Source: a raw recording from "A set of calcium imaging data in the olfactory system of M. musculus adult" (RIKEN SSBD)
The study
The authors use in vivo two-photon GCaMP imaging in adult mice at several levels of the olfactory system (sensory neuron cell bodies, their axon terminals in bulb glomeruli, mitral/tufted cells) to compare activity during nasal airflow and during odors at several dilutions.

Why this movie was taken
It is one of a series of recordings of olfactory sensory neuron cell bodies in the olfactory epithelium of an anesthetized mouse, given different odors or airflow. Here the odor is benzaldehyde 1:1000 (name and dilution inferred from the label 'Bz1000'). Indicator: GCaMP3, brighter when calcium rises. Both panels show the same 378 x 119 µm field, 0.99 µm per pixel. Top: fluorescence in gray, fixed contrast, lightly smoothed. Bottom: dF/F against the mean of 4-9 s, 3 µm blur; black no change, red +18%, yellow +48%, white +90% or more, blue -15%, cyan -30%. 332 frames, 0.105 s apart, 0.0 to 34.8 s of a 35 s recording. Stimulus times are not recorded; onset near 11 s is only inferred from sampled trials of the series, and the offset is unknown. No motion or bleaching correction; detector offset not subtracted, so dF/F values are approximate.

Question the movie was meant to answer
Does calcium in these sensory neuron cell bodies change around the presumed odor period, and if so in which cells, when and in which direction?

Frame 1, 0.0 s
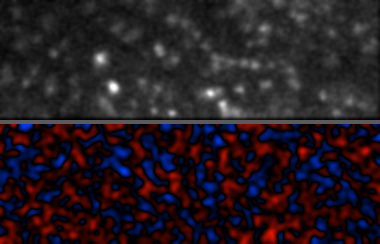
These are olfactory sensory neurons in the epithelium of an anesthetized mouse, resting before the presumed odor. From other work, each mature neuron typically expresses one odorant receptor, and neurons with different receptors are intermingled within a zone, so an odor should recruit scattered cells. Odorant binding at the cilia activates Golf and adenylyl cyclase III; cAMP opens cyclic-nucleotide-gated channels, and calcium-activated chloride efflux adds to the depolarization. In the soma, GCaMP3 probably reports mainly calcium entering through voltage-gated channels during firing, slowly and smoothed over many spikes. Benzaldehyde could therefore raise calcium in neurons with matching receptors, or lower it where it blocks ongoing receptor activity or stops spontaneous firing. Airflow itself may also excite some neurons.

At this moment a few somata are bright, many more are dim, and some line up in a chain, perhaps following the tissue's folding. Bright cells may hold more resting calcium, express more GCaMP3 or lie nearer the focal plane; one image cannot separate these. No neuron clearly departs from its baseline: the small rises and dips form a patchwork across the tissue, unrelated to the somata, as expected from photon noise over dim cells. A real response should be cell-sized and persist over successive frames.

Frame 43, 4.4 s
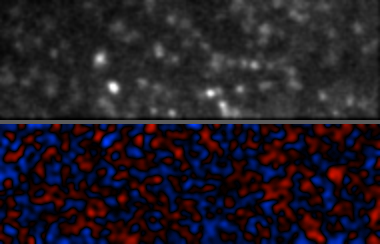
The sensory neurons stay at rest: over these 4.4 s no soma shows a calcium rise or fall that lasts. The same few somata remain brightest and the chain of dimmer ones holds its place, so the tissue is steady enough to follow single cells. Rises and dips change place from one sampled moment to the next, including a roughly cell-sized rise over dim tissue at 4.4 s that was absent just before, so none yet counts as a response.

This does not mean the neurons are silent. In other work many olfactory sensory neurons fire spontaneously at low rates, partly from basal activity of their receptor, and GCaMP3 reports isolated spikes poorly. Sparse firing could therefore continue unseen, while a strong burst should have left calcium raised in one soma for several frames. The steadily bright cells thus probably reflect resting calcium, indicator level or focus rather than bursts. If air is already flowing, it is not visibly driving these neurons.

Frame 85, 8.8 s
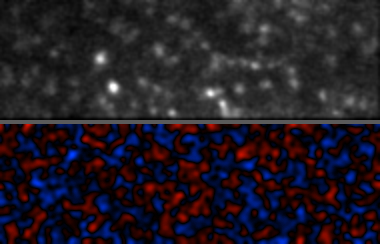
The sensory neurons remain at rest, with no soma showing a calcium rise or fall strong enough to count. The cell-sized rise at 4.4 s is gone by 5.2 s. Another, at 7.4 s, falls on or beside a dim soma in the middle of the field, but lasts only one 0.1 s frame. Calcium bound to GCaMP3 does not vanish that fast: in beating heart cells its fluorescence takes about 0.2 s to decay (PMC4630588), and a burst would keep a soma raised over several frames. Photon noise over a dim cell therefore explains both better than spontaneous firing.

The brightest somata and the dimmer chain keep their brightness and position, so calcium entry and extrusion probably stay balanced in these cells. Low spontaneous firing could still be hidden. Because this interval lies almost entirely within the 4-9 s baseline, any steady firing, including any driven by airflow, would be built into that reference. A later odor response would therefore appear as a departure from this ongoing state, not from silence.

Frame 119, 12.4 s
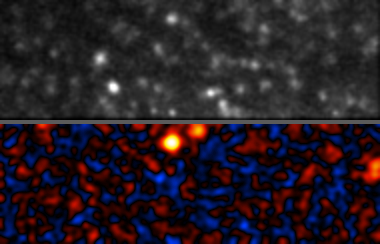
Three sparse sites now raise their calcium almost together, the first clear response in this field. A soma that was dim at rest, its neighbour about 30 µm away at the edge of the imaged field, and a site at the field's far edge all begin rising between 11.2 and 11.8 s. By 12.4 s the first has climbed to about +80-90%, the neighbour holds near +40%, and the edge site, broad enough to include more than one cell, is at about +30% and still rising. Two weaker sites far from these, only about +10%, may be starting in the same second. The brightest resting somata and the chain show no clear rise, so this is not tissue movement, and resting brightness did not predict responsiveness. One dim soma slips 4-7% below its reference, but from about 8.5-9 s, before the shared onset, so the stimulus did not start it.

The shared onset, near the presumed odor time, suggests a common stimulus. Probably benzaldehyde binds receptors on these few neurons, and cAMP-driven depolarization makes them fire, with somatic calcium building up over successive spikes. Their different amplitudes could reflect receptor affinity, focus or resting fluorescence. A change in airflow is a weaker explanation: in a recording of this same field labelled airflow, nearly every soma rises, whereas here most stay flat.

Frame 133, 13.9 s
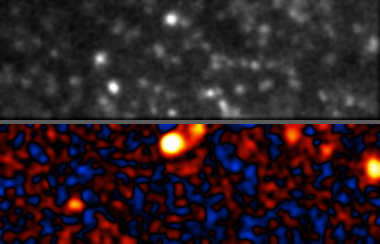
The responding neurons keep accumulating calcium, and weaker ones join them. The first soma passes +90% by about 12.6 s and reaches roughly +160% by 13.9 s, well beyond the top of the dF/F scale, so it now rivals the brightest resting cells. The site at the field edge climbs from about +30% to +70%, while the first soma's neighbour holds near +40%. Spikes are therefore probably still bringing in calcium at least as fast as the cells remove it.

A dim soma far from these three, which had been edging up since about 12 s, reaches roughly +30%, and two sites on the field's other side reach about +20-25%. A second dim soma near the first of these is just emerging at about +10%. The weaker cells thus start within a second or two of the strong ones but climb more slowly, as lower-affinity receptors or weak firing would produce.

One of the brightest resting somata, in the middle of the field, has meanwhile slipped 3-5% below baseline since about 12 s. That is small but exceeds its own earlier fluctuation of about 1%, so it may be the start of suppression; slight focus change is the other possibility.

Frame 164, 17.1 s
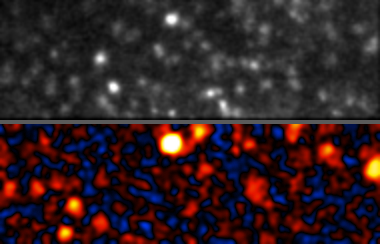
The strongest sensory neurons hold their calcium high while weaker ones continue to join. The first soma sits flat near +170%, its neighbour near +40% and the edge site around +65-70%, so calcium entry probably now roughly balances removal. In other work, calcium and calmodulin feed back on the cAMP-gated channels and adapt these neurons (PMC7198493), but only the edge site eases slightly here. GCaMP3 itself decays within a fraction of a second, so a plateau of several seconds points to continued firing or slow calcium clearance rather than to the indicator.

A dim soma about 30 µm from the late responder seen earlier becomes clear by 15 s and reaches about +45% by 17.1 s. The two faint sites across the field persist near +25-30%, so they are real responders. Several other rises reach about +20-30%, one on a bright chain soma previously unchanged. This staggered recruitment fits lower-affinity receptors reached as odor builds up in the mucus, although a slight focus shift could mimic the weakest rises.

The resting-bright soma in mid-field stays about 4% below baseline, so its small fall now lasts; suppression of ongoing firing would fit.

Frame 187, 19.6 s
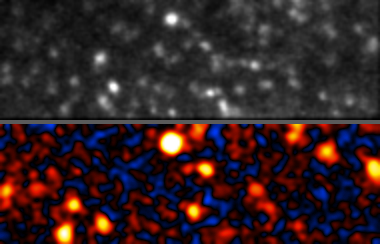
The sensory neurons are still being recruited: the weak rises noted at 17.1 s keep growing in three dim somata while the first responders hold their plateau. Two in the middle of the field, one lying along the line of dimmer cells, and a third near the late-responding pair each climb from about +15-30% to +50-60%. The later member of that pair rises from about +45% to +85%, while its partner stays near +45%. About twenty separate sites are now raised, including a dim one at the field edge opposite the first edge site.

Spikes in these neurons are therefore probably still bringing in calcium faster than it is cleared, about 8 s after the first onset. Odor still accumulating around lower-affinity receptors would fit, as would slow integration of weak firing. Two resting-bright somata join more gently, a chain cell near +30% and another near +20%, so responders are not all dim. Other bright somata do not rise, and the cells rise at different rates, so a focus shift is unlikely.

The first soma stays near +170%, its neighbour near +40% and the edge site near +65%, so the earliest cells show little adaptation. The mid-field bright soma remains about 4-5% below baseline.

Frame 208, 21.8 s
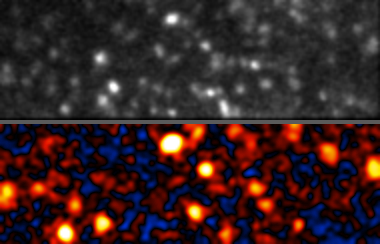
The sensory neurons reach a turning point about 10 s after the first onset: later, weaker responders still gather calcium while the earliest begin to lose it. The mid-field soma along the line of dimmer cells climbs from about +60% to +85%, its mid-field companion from about +50% to +75%, and the third dim soma from about +55% to +75%. The bright chain soma reaches about +38%, a dim neighbour about +30% and the other resting-bright soma about +33%.

From about 21 s the first soma eases from +170% toward +160%, the edge site slips from about +65% to +60%, and the earlier member of the late-responding pair and the weak sites across the field each lose a few percent. Cells that started at different strengths turning down together suggests that the drive itself is falling. In three other recordings of this same field, with two other odors or airflow, calcium also turns down near 20.5-21 s, so odor delivery probably ends about here. The late climbers could still be reading odor left in the mucus.

The bright mid-field soma that had stayed 4-5% low starts to recover in the same second, as expected if the odor had been suppressing it.

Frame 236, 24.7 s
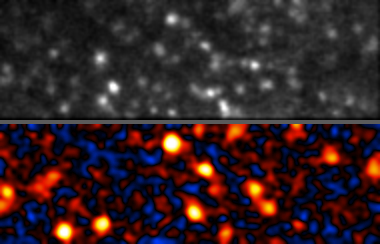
The earliest responders are now clearly losing calcium while later recruits hold theirs, so the neurons no longer move together. The first soma falls from about +160% to +115%, its neighbour drifts from about +35% to +23%, and the broad edge site falls from about +60% to +37%. The earlier member of the late-responding pair fades from about +40% to +20%, while its partner stays near +85%. The mid-field pair also holds at about +75-85%, and the dim chain cell rises from about +30% to +45%, with its brighter neighbour near +40%. Across the field, one weak responder fades as a separate soma only about 10 µm away rises to nearly +40%.

Removal therefore probably exceeds calcium entry in the fading cells. Because they turned down together near 21 s, at the time other recordings of this field also turn, the end of odor delivery explains their fall better than adaptation, though calmodulin-dependent desensitization may add to it. The holding cells could be sensing odor that lingers, or clearing calcium slowly. Bleaching is unlikely, since a very bright non-responding soma keeps its brightness. The mid-field bright soma is back at baseline, so its small dip spanned roughly 12-21 s.

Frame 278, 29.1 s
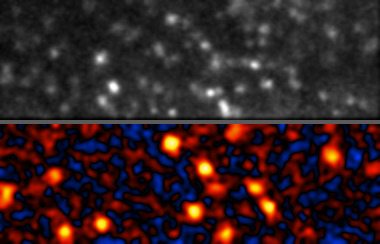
The early and strongest sensory neurons keep losing calcium, so removal probably exceeds entry in them. The first soma falls from about +115% to +65%. The later member of the late-responding pair declines from about +85% to +50%, while its partner returns close to baseline. The first soma's neighbour fades to about +15%, and the broad site at one field edge drops from about +37% to +18%. The mid-field pair now separates: the member along the line of dimmer cells falls from about +85% to +60%, its companion only from about +77% to +66%.

The loss is gradual and not universal. The dim chain cell reaches nearly +60%, its brighter neighbour holds near +43%, another resting-bright soma climbs from about +38% to +48%, and the late soma across the field reaches about +43%. A very bright non-responding soma stays steady.

The common turn-down near 21 s still favors odor withdrawal, with each cell then following its own time course: calcium half-gone in about 5 s in the first soma, still growing in the slowest cells. Benzaldehyde lingering near sensitive receptors, or slow clearance, could sustain them. Slow tissue drift is a poor explanation, because several of the late-rising cells show no such late rise in recordings with two other odors. No soma falls below baseline in this interval by more than slight edge effects.

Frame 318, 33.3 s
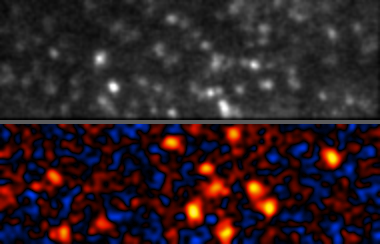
The sensory neurons keep diverging: the fading cells lose more calcium while several others hold theirs. The first soma falls from about +65% to +40%, and the later member of the late-responding pair and the third dim soma near it from about +50% to +32%. In the mid-field pair, the member along the line of dimmer cells falls steadily from about +60% to +27%, while its companion stays near +60%. Calcium entry has therefore probably dropped at different times in different cells.

The dim chain cell stays near +58%, its brighter neighbour and the resting-bright soma near +45%, the late soma across the field near +44%, and another chain soma creeps from about +27% to +33%. These were the slow risers and are now the slow fallers, as expected if residual odor still drives them or if they handle calcium slowly; continued firing is likely but not shown.

So the response seen here is a sparse, staggered calcium increase, with decay still incomplete near the recording's end. The one fall with stimulus-like timing was the small dip of a bright mid-field soma from about 12 to 21 s. A faint dark rim beside another bright soma deepens steadily to about 8% and fits slow tissue drift, not suppression.

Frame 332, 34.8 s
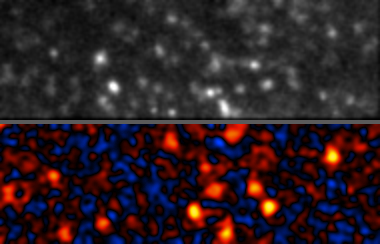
The neurons end the recording with their calcium still divergent, and little changes in this last second and a half. The brighter partner of the mid-field pair and the dim chain cell hold near +55%, the late soma across the field near +48%, and the resting-bright soma and bright chain cell near +42%. The first soma continues down to about +35%, and the fading member of the mid-field pair slips only from about +27% to +23%.

Lingering odor with continued firing, or slow calcium clearance, probably keeps the high cells up; GCaMP3 decays too fast to hold them for many seconds. The offset is not recorded, but the common turn-down near 21 s makes odor withdrawal the likelier start of the decline, with adaptation possibly adding to it. Across the recording, calcium rises in sparse, separate somata from about 11 s onward, with cell-specific climb and decay. One bright soma dips by about 4-5% between about 12 and 21 s, weak evidence for suppression. Airflow alone is unlikely to explain the pattern, since in the airflow recording of this field nearly all somata rise.

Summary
Each mature olfactory sensory neuron typically expresses one odorant receptor, so an odor should recruit only matching, scattered cells. Binding raises cAMP, opens cation channels and drives spikes; GCaMP3 in the soma then probably reports mainly calcium entering during firing.

The neurons showed no response until about 11 s. Between 11.2 and 11.8 s, three sites began rising almost together, and the strongest soma reached roughly +170% by 15 s. Weaker neurons started within the next few seconds but climbed more slowly. By 19.6 s about twenty separate sites were raised, while most somata between them stayed near baseline. One very bright soma sat 4-5% below baseline from about 12 to 21 s.

Near 21 s the early responders turned down together. The first soma fell to about half in 5 s and to about +35% at 34.8 s, whereas slow risers peaked later and several stayed near +40-55%. Recovery was incomplete.

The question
The movie answers most of this. Calcium rises, in which cells and when is clear: three sites stand out at 12.4 s, about twenty at 19.6 s, and several late responders persist at 34.8 s, all against a patternless baseline at 0.0 s. Most responders were dim at rest, but a few resting-bright somata also rose. The opposite direction has one candidate: the small dip of a bright soma that begins and ends with the response. A second, dim soma dipped from about 9 s, before the onset, so the stimulus did not start it.

Stimulus times are unrecorded, but other recordings of the same field turn up near 11 s and down near 20.5-21 s, so a stimulus of about 10 s is likely. Airflow alone does not fit: in the recording labelled airflow, 80% of 55 somata rose by more than 10%, against 20% here. Two other odors each recruited a largely different set of cells. Benzaldehyde is therefore the likely cause. The fall after 21 s probably begins with odor withdrawal; adaptation and slow clearance may add to it.

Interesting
1. Slow risers are also slow to fall: chain cells and a resting-bright soma kept gaining calcium until about 28-32 s, long after the early cells turned down. Benzaldehyde lingering at some receptors or slow calcium handling could cause this. Fairly sure of the pattern, since several of the same cells show no late rise with the other odors; not sure of the cause. Test with timed pulses of different length and several dilutions.

2. The bright mid-field soma dips about 4-5% during the odor period, several times its own fluctuation, and dips about 2% with amyl acetate but rises with airflow. Odor may suppress receptor-driven spontaneous firing there. Moderately sure of the dip, low confidence in suppression, because slight focus change could contribute. Test with repeated trials and a calcium-insensitive reference label.

3. Close neighbours respond differently. Two somata about 10 µm apart, far across the field, look like one site that moves: one fades after 21 s as the other rises to nearly +50%. Different receptors are likely, since the tissue shifted by less than 0.2 µm. Fairly sure they are two cells. Test with receptor identification after imaging.

